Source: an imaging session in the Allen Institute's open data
# A visual cortex that often rings between pictures when the mouse sits still

The mouse in this session was meant to report changes in a stream of flashed pictures. It tried for about a quarter of an hour, then largely gave up and spent much of its time sitting still. In that state its primary visual cortex (V1) often did something striking. After a picture vanished, activity across thousands of neurons collapsed, burst back and collapsed again, while the screen stayed a constant grey. This ringing was nearly all or none, and it all but stopped as soon as the mouse began to run. Yet it left the cells' report of the next picture intact.

The session holds two more surprises. One thin sheet of cells, only about 200 µm deep, answered before the cells just above and below it. And cells carried a trace of each picture for a minute or more, in a task that requires half a second of memory.

## The circuit and the experiment

In the textbook circuit, signals from the eye pass through the thalamus and enter V1 mainly in layer 4. They spread up to layers 2 and 3 and down to the output cells of layer 5. The cortex also projects back to the thalamus, and this loop can oscillate when an animal is quiet.

The mouse was a six-month-old female whose neurons, excitatory and inhibitory alike, made a fast calcium indicator (jGCaMP8s) tethered to ribosomes, which concentrates the signal in cell bodies. Eight planes of one 400 µm wide column, at nominal depths of 53 to 316 µm, were each imaged 10.7 times a second. Flashes fell at all phases of this cycle, so averages resolve times finer than one frame. The planes yielded 3,344 neurons, not counting 43 probable duplicates. Activity is given as ΔF/F, the percentage rise in fluorescence over a cell's slowly varying baseline. Differences between such percentages are called points.

The animal was still in training on the Allen Institute's change detection task. One of eight natural pictures flashed for 250 ms every 750 ms and repeated until another replaced it. Licking just after a change earned water. The hour held 4,796 flashes and 318 changes, with no flashes omitted. Five minutes of grey screen came before and after, and a short film closed the session. All measurements below come from this one session; the mechanisms are interpretations.

## 1. After each picture the column either recovers or rings

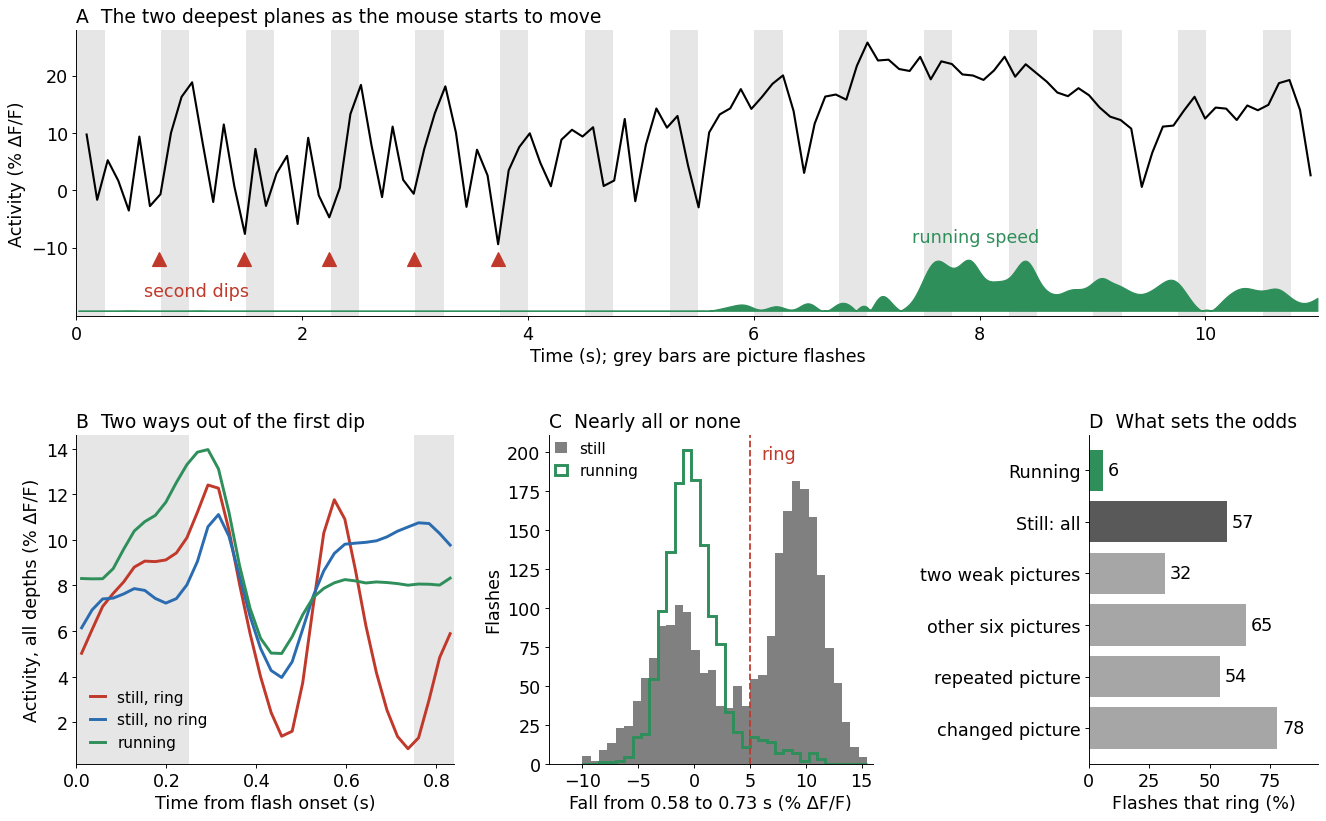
On average, population activity peaked about 300 ms after flash onset and then plunged to a low near 460 ms. This first dip appeared whether the mouse was running or still. It was more than the end of a response, because activity fell on average to between 2 and 5% ΔF/F, below the 8% that the same cells held on a steady grey screen.

The column then took one of two paths. After some flashes it climbed out of the dip and stayed up. After others it burst to about 11% at 575 ms and fell to about 1% at 735 ms. This burst and second dip are what I call a ring. The two dips lay about 270 ms apart, the period of a 3.7 Hz rhythm.

Intermediate outcomes were uncommon. The fall after the burst clustered around two values, roughly zero and nine points. Counting any fall above five points as a ring, 36% of all flashes rang. The column acted as a unit: two random halves of the population agreed on whether a flash had rung 98% of the time. The second dip lowered activity significantly in 68% of cells and raised it in 4%. It reached about 90% of cells in the three deepest planes and 47 to 65% higher up.

Movement of the brain is an unlikely cause. It should brighten some cells as it dims others, and it should be worst during running, when rings were rarest. The tissue around the cells dimmed too, by 5% against 7% in the brighter cell bodies, but it lost only about half as much light, too little for spill-over to explain the dip. Nor was this a background rhythm that happened to be caught. When the mouse sat still before a steady grey screen, only 2.5% of comparable intervals contained such a fall.

Electrical recordings have found visually evoked 3–5 Hz oscillations in mouse V1 (Einstein and colleagues, 2017) and tied this rhythm to the loop with the thalamus (Nestvogel and McCormick, 2022). The ring is probably the same phenomenon, seen cell by cell. A plausible mechanism is that the end of a picture leaves thalamic cells inhibited, and that a deep enough pause makes them fire a rebound burst, which starts another cycle. That would explain the threshold-like behaviour, and the first dip was indeed deeper on flashes that went on to ring. The thalamus was not recorded, however. The next flash also always arrived during the second dip, so the session cannot show how long the ringing would last, or how far the flash schedule favours it.

## 2. Movement and the picture set the odds of a ring

Rings followed 57% of flashes when the mouse was still and not licking, and 6% when it ran faster than 2 cm/s. Even shuffling at 0.3 to 1 cm/s cut the rate to 16%. The switch was abrupt. In the seconds before a running bout, about half of flashes rang. Of the first two flashes in each bout, almost none did. Ringing returned over two to three seconds once the mouse stopped.

In the still mouse, the picture mattered too. The two pictures that drove the population least rang 32% of the time, against 65% for the other six, and this gap held in both halves of the hour. A newly changed picture rang 78% of the time, a well-repeated one 54%. What varied was chiefly the probability. When a ring occurred, its mean size was between 9 and 10 points for every picture.

It is tempting to read ringing as the mark of a mouse that has quit, but the timing argues otherwise. Rings appeared within the first seconds of the task. They followed 58% of still flashes in the first ten minutes, when such flashes were scarce, and 47% in the last ten. Giving up mostly supplied more stillness.

The likely arrangement is a gate and a trigger. Arousal that accompanies movement would hold the loop out of its bursting mode, and when that hold is released a strong volley of input could set it off. Arousal is inferred here from movement alone, however, and Einstein and colleagues found their oscillation about equally often at high and low arousal. Familiarity is known to promote similar oscillations (Gao, Lim and Chubykin, 2021), so training may have contributed, which one day cannot test.

## 3. Ringing spares the next picture and faintly echoes the last

A flash that lands in the second dip meets a cortex near its lowest activity, and the oscillation has been reported to reduce visual responses. That did not happen here. In the still mouse, cells reached the same level for their preferred picture whether or not the preceding flash had rung (ratio 1.00, 95% interval 0.96 to 1.03). Running, by comparison, raised that level by 24%. Rings did not explain the mouse's failures either. It caught 13 of 115 changes that followed a ring and 9 of 177 that did not.

The burst depended only partly on what had just been shown. Among about 1,500 selective cells, it stood 15 points above the dips on either side after a cell's preferred picture, and 11 points after the others. Most of the burst was therefore shared. But the difference between preferred and other pictures, which had been fading since the flash ended, widened again during the burst, from 13 to 16 points. The simple decay of leftover calcium would not do that.

A ring therefore looks like a common drive laid over the picture code, slightly favouring the cells that have just been active. One guess as to why it costs so little is timing: the next picture's signals reach the cortex just as the loop is due to rebound anyway.

## 4. A thin, fast sheet lies at about 200 µm

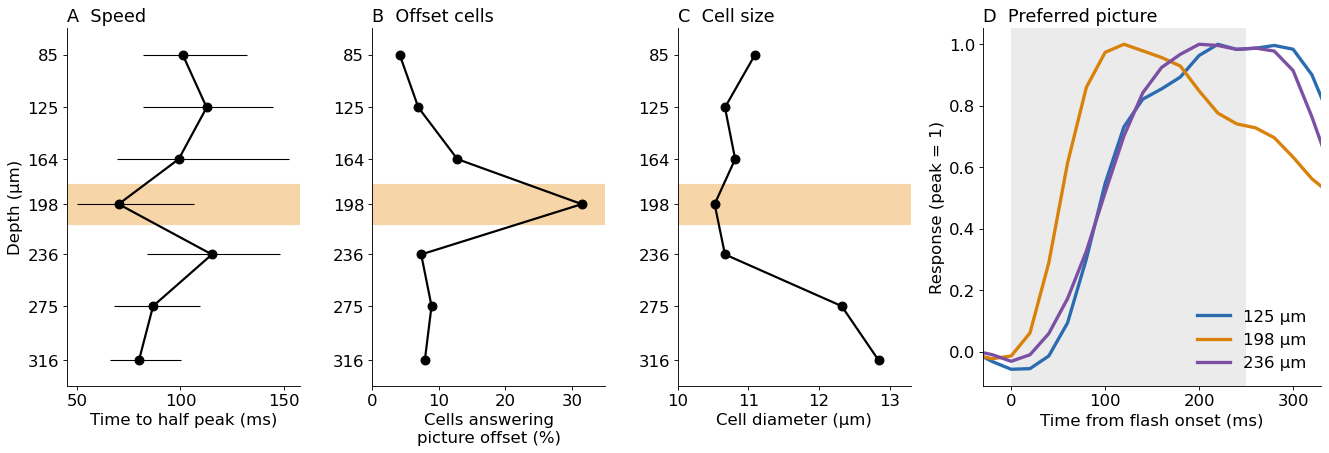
Cells at 198 µm reached half of their peak response a median of 70 ms after their preferred picture appeared. Cells in the plane just above took 99 ms, and those just below took 115 ms. Deeper still, responses quickened again, to 87 and 80 ms, so the deepest cells were nearly as fast as the sheet. (The bars in panel A span the middle half of cells, and the sparse top plane is left out.) The 198 µm plane led its neighbours whether the mouse ran or sat, among cells with similar response sizes, and in all four quarters of the field. It was scanned at the same instant as the plane above it, so a clock error cannot explain the lead.

The same sheet marked the end of a picture. At 198 µm, 31% of cells gave a fresh, sharp response when a picture disappeared, against 13% just above and 7% just below. This plane also held the most cells, 591, and the smallest, about 10.5 µm across, though its neighbours were almost the same on both counts. In the two deepest planes cell bodies were larger, 12 to 13 µm.

Responsiveness rose with depth, as O'Herron and colleagues (2020) found with gratings. At least one picture excited 34% of cells at 85 µm and 81% at 316 µm, and 61% overall. Climbing out of a ring can mimic a response, and without the flashes that followed rings these figures were 22%, 67% and 43%. The film showed the same gradient, reliably driving 26% of cells at 85 µm and 83% at 316 µm.

Prompt signals at both onset and offset are what direct thalamic input should produce. My guess is that the sheet is layer 4, with the slow plane beneath it and the large, fast cells below that belonging to layer 5. But layer 4 is usually found near 350 µm. Either this cortex was thin or compressed under its window, or the nominal depths are too small, or the sheet is a thalamus-fed part of layer 3. Without anatomical labels the name remains open. The functional boundary is sharp in any case, and pooling these planes as "layer 2/3" would hide it.

## 5. Suppressed cells fill the gaps, unless the column rings

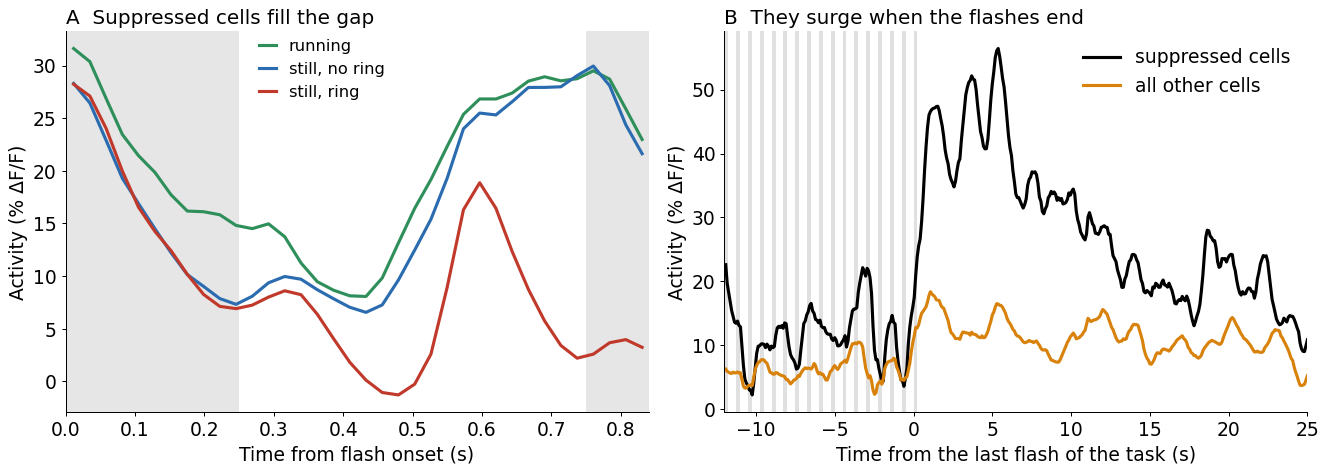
At least one picture suppressed 23% of all cells. A core of 184 cells, 5.5% of the population, was suppressed broadly, typically by six of the eight pictures. They made up 4 to 8% of every plane, and 99% of them showed the suppression again on a separate set of flashes.

These cells ran opposite to the stimulus. Panel A follows them through flashes that came after a gap without a ring. In the still mouse they fell from about 27% ΔF/F to 9% during such a flash, then climbed back to 29% by the end of the next gap. That is about twice their level on a steady grey screen, so the gap does more than return them to rest. A ring cut the climb short and left them at 3%, where they stayed through the following picture.

Running doubled their average activity during the task, against a 16% rise in other cells. The loss of rings probably accounts for much of this, since without a ring they climbed nearly as high in a still mouse as in a running one. It is not the whole cause, because running also raised them by about 40% on a steady grey screen.

When the flashes ended for good, these cells rose from 12% to 43%, while other cells rose from 6% to 13%, and they took more than ten seconds to settle. The surge is only a single event. It began while the mouse was still, but running, which started three seconds later, may have prolonged it.

They resemble the VIP interneurons described in this task, which are suppressed by familiar pictures and ramp up when an expected picture fails to come (Garrett and colleagues, 2020). Their type is unknown here, and they may include excitatory cells. Release from inhibition driven by the pictures could explain them, without any prediction of the next flash. Whatever they signal between pictures, it is cut short in more than half of the gaps when the mouse is still.

## 6. Cells adapt in one flash and need a minute or more to recover

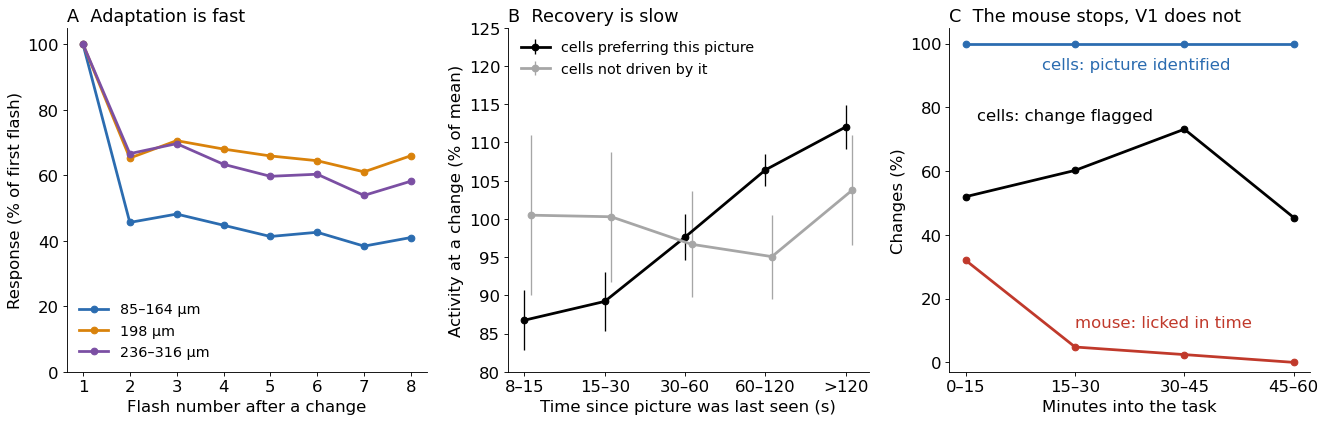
Among 1,389 strongly driven cells, the second flash of a preferred picture evoked only 58% of the response to the first. The next six repeats took away little more. By flashes four to eight, cells at 198 µm kept 65% of their response and deeper cells 59%, but cells at 85 to 164 µm kept just 42%. These figures measure the rise from just before each flash. If activity left over from the previous flash is counted, the loss is milder and the contrast smaller, with 79%, 78% and 68% kept.

Recovery was far slower than onset. When a picture returned after more than two minutes away, its cells were 27% more active than when it returned within 30 seconds. The increase was graded with time away (rank correlation 0.36 across 311 changes, beyond all of 2,000 shuffles) and ran in the same direction for all eight pictures. It was not explained by running, ringing or time in the session. Cells not driven by the returning picture showed no trend, although their signal was noisier. Lingering calcium would have produced the opposite effect.

The loss seems tied to the picture more than to the cell. If cells simply tired, one that had just been driven by a different picture should answer the new picture weakly. Instead its activity was within about a tenth of that after a picture that did not drive it. Leftover calcium could hide a little fatigue, but there was no sign of a large deficit.

Depression of the particular synapses that carry each picture fits these results, perhaps with a further stage of it between the fast sheet and the cells above. Modelling has shown that such depression can supply the short memory this task needs (Hu and colleagues, 2021). Here the adaptation has a slow component as well. The response to a change reports that the picture differs from the last one, and on average it grows with how long that picture has been away.

## 7. The picture code holds steady while the mouse gives up

The mouse caught 16 of 50 rewardable changes in the first 15 minutes and only 6 of 242 afterwards (panel C above). Even the early rate was only about twice chance, since it then also licked after 15% of comparable unchanged flashes. The later rate was close to chance. It had not lost all interest in water, since it licked within four seconds of 20 of the 21 free drops given later on.

V1 showed no matching decline. The population's response to a single flash identified the picture on all but 2 of the 4,796 flashes, each tested on data kept apart from training. A readout trained on the first quarter of an hour was still 99% correct in the last. Among 1,292 well-driven cells, 71% kept the same favourite picture from the first half hour to the second. Random halves of the session agreed for 75%, so most apparent switching was noise and true drift was small.

Change signals survived as well. A readout of single flashes, set to mistake only 1% of repeats for changes, flagged 58% of the changes the mouse missed and 64% of those it caught. Cells preferring the new picture were about equally active on hits and misses, although 22 hits, some of them probably lucky, could not reveal a subtle difference.

The failure therefore probably lay beyond this column, in motivation or in a link from change to licking that training had not yet made firm. The animal's state altered the time between pictures far more than the message about them. It set the odds that the column rang and that the suppressed cells got their turn, while the identity of each picture came through all hour.

